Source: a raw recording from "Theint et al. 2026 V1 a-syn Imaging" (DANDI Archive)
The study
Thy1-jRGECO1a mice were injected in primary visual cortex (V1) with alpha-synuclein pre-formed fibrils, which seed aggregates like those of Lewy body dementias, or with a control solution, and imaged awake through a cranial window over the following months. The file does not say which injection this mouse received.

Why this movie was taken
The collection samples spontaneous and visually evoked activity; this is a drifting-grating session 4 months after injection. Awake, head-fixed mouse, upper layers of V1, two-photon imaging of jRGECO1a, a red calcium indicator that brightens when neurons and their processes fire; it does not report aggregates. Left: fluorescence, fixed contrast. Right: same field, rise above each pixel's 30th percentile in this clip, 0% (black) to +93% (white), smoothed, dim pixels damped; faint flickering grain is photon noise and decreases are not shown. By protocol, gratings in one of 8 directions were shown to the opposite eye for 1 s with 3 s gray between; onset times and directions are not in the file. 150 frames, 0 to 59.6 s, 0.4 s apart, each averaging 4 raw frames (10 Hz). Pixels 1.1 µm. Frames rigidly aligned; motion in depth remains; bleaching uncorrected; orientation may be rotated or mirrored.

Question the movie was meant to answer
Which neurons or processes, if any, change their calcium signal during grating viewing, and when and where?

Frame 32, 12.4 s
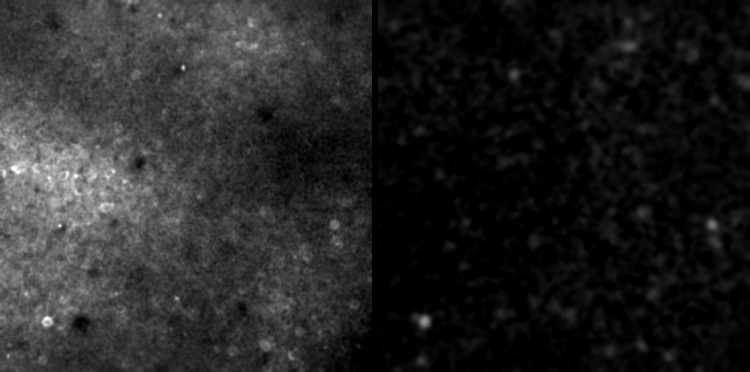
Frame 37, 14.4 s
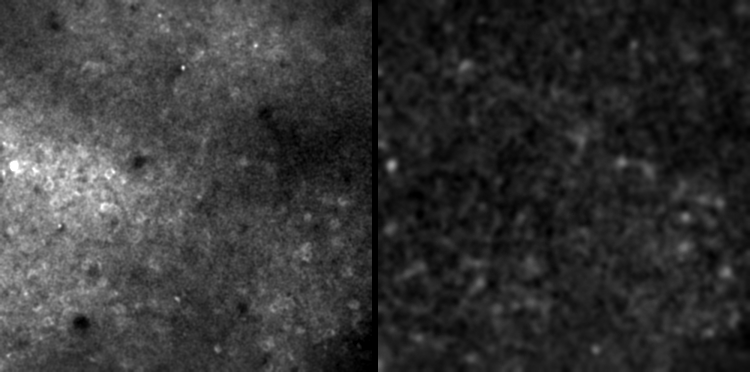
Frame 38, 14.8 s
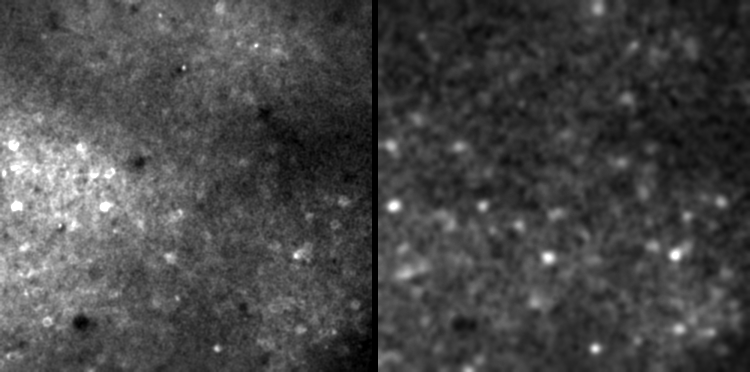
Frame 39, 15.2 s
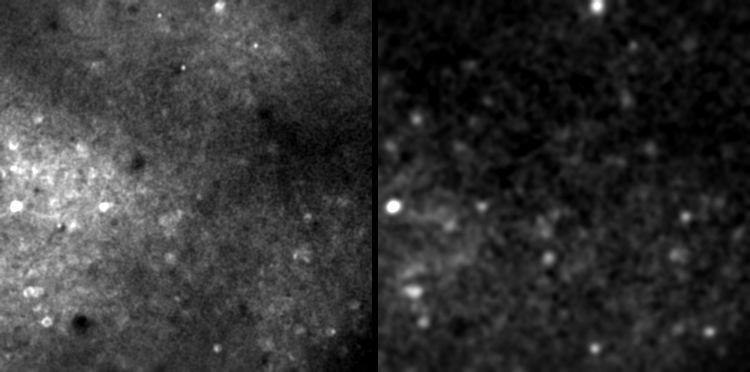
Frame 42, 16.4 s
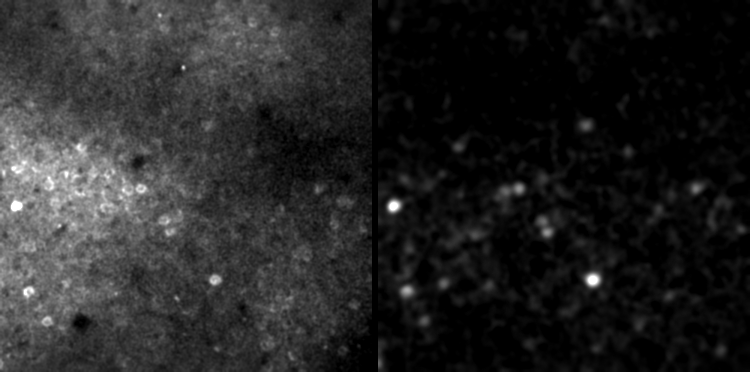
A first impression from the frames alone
Strong and weak cycles alternate, giving an 8 s beat for the first half that later disappears. The largest volleys (about 5.6-6.0, 14.8, 22.0-22.8 and 30.4-31.6 s) are roughly 8 s apart. The rises between them (10.0, 18.8, 26.4-26.8, 34.8 s) are weaker or recruit few bright somata. Deep troughs at 11.6, 19.6, 27.6 and 35.6 s are also 8 s apart. The intermediate points 15.6, 23.6 and 31.6 s are filled with active somata instead of silence. From 35.6 s on, a trough comes every 4 s. The notes describe only the 4 s rhythm. Every second cycle may be stronger because response strength alternates (adaptation and recovery), because the direction order alternates favoured and unfavoured stimuli, or because a slow rhythm near 0.1 Hz (arousal or vasomotion, both known in awake cortex) interacts with a 4 s stimulus.

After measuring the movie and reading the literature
Every second activity cycle stronger, in one clip
For about half a minute every second four-second cycle of activity in this mouse's visual cortex was stronger, but this was seen in one recording and in none of five others, and without the stimulus order or the animal's behaviour its cause cannot be told from ordinary trial-to-trial variation.

What would settle the cause, the grating times and directions, the animal's running and pupil, and the full recording, was not available, so the cause is untested.

In this awake mouse's visual cortex the neuropil and cell bodies of the whole field brighten and dim about every 4 s, the period of the gratings. The first reader saw every second cycle stronger for about 36 s. In this one clip that is largely right. Cut from the start of the clip, the mean of nine successive cycles alternates in 8 of 8 steps and the number of active cells in 7 of 8; 126 of 214 cells lean the same way. Dips between cycles alternate in depth too. The 8 s component is 4.5% in the first 36 s, close to the 4 s component of 5.1%, and 1.4% at the end. My first test missed this because it cut the cycle at 3.6 s, where strength does not alternate reliably.

How firm is it? Because the grating onset is unknown, the best of ten cuts must be compared with shuffled cycles: p is 0.06-0.11 in the claimed window and 0.012-0.05 over the whole clip. With frequency left free, shuffling gives 0.002-0.004 for the whole clip and 0.07-0.13 for the window; against noise with short memory, 0.14. No single event carries the peak, but the volleys are unevenly spaced and two intervening ones are of similar size. None of five other movies shows it, including one of the same mouse at the same age; in three of them a beat of this size would usually have been found.

It is unlikely to be an artefact. A fixed bright punctum does not follow, averaging suppresses most aliasing frequencies, and the component has nearly the same phase down the scan. Excerpting could not create it, but 60 of 150 s were seen.

The likeliest account, at 45%, is ordinary shared variation between trials that alternated by chance. Such shared gain changes, tied to running, are known in mouse V1 (PMC11575896). A lucky order of directions (25%) would do the same; cycles two apart do not share the same cells, which rules out only its simplest form. A brief slow network rhythm (20%) remains possible. Adaptation should have recurred in other files. Vasomotion, known to follow a 0.25 Hz stimulus (PMC11023696), finds little support in two noisy vessel sections.

The source preprint could not be opened, so its absence there is unverified. What is new is small: one clip, about nine cycles, unexplained.

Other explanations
1. Direction order that happened to alternate favoured and unfavoured directions: 25%. For: would give alternating strength in one file only. Against: population vectors two cycles apart are not alike at any start phase (lag 2 r -0.20 to -0.28; lag 1 -0.02 to -0.10), so the same directions were not simply repeated; several favoured directions would escape this test.
2. A transient slow network or arousal rhythm near 0.1 Hz interacting with the 4 s stimulus: 20%. For: field-wide, nearly in phase, peak at 0.125 Hz in the whole clip. Against: residual power spread over 0.083-0.133 Hz, AR(3) frequency-free p=0.14, absent in the same mouse's other file. No behaviour to test it.
3. Adaptation and recovery (strong response followed by weak): 5%. For: response size does alternate. Against: same protocol, 0 of 5 others, and it stops.
4. Vasomotion or haemodynamic shading: 3%. Against: two vessel-hole areas show no clear 8 s component and individual somata are recruited. Holes are small and noisy; one of 11 lags reached r=0.30; one hole is above its spectral median (9.4 vs 4.8 px).
5. Artefact of imaging, projection or excerpting: 2%. One optical plane, no projection. Averaging 4 raw frames passes at most 6% of signals near 2.4, 2.6, 4.9 and 5.1 Hz; a pulse near 10 Hz could alias, but would shift phase down the scan, and the 8 s component stays within 12-32 degrees in all row and column bands. The right panel's baseline plays no part, since the left panel was measured. Excerpting cannot create the beat but can flatter it: these are 60 of 150 s. Depth motion not measured.

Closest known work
Nearest opened: PMC11575896 (passages), shared trial-to-trial gain fluctuations in mouse and marmoset V1, in mice tied to running. Same: population-wide variation of response strength between trials. Differs: fitted latent gain with running measured; no every-second-trial pattern in the passages read. Left as new: only that the variation here alternated for about nine cycles in one clip.
PMC11023696 (passages): spontaneous vasomotion near 0.1 Hz and vasomotion locked to a 0.25 Hz visual stimulus in awake mice. Same: slow field-wide optical signal at a similar drive rate. Differs: vascular signal; no half-frequency response in the passages read.
PMC8397750 (passages): week-to-week gain variability in V1; different timescale.
PMC4534383 (abstract only): shared multiplicative and additive cortical variability.
Searches for alternating or period-two responses returned no matching paper.

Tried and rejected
My first odd-even test used one start phase (3.6 s) and found no strength alternation, even a reverse lean in cell number (peak p=0.19, mean 0.26, cells 0.08); rejected as the wrong cut after the sweep. Population-vector similarity two cycles apart: none. Overlap of active cells among the volleys at 5.8, 14.8, 22.4 and 31.6 s: no significant excess in the four pairs tested; 10.0 vs 18.8 s gave p=0.009, one of nine pairs, uncorrected. Vessel-hole area: no clear 8 s component, noisy. Drift, duplicates, saturation, punctum, aliasing. Not possible: stimulus log, running, pupil, full recording.

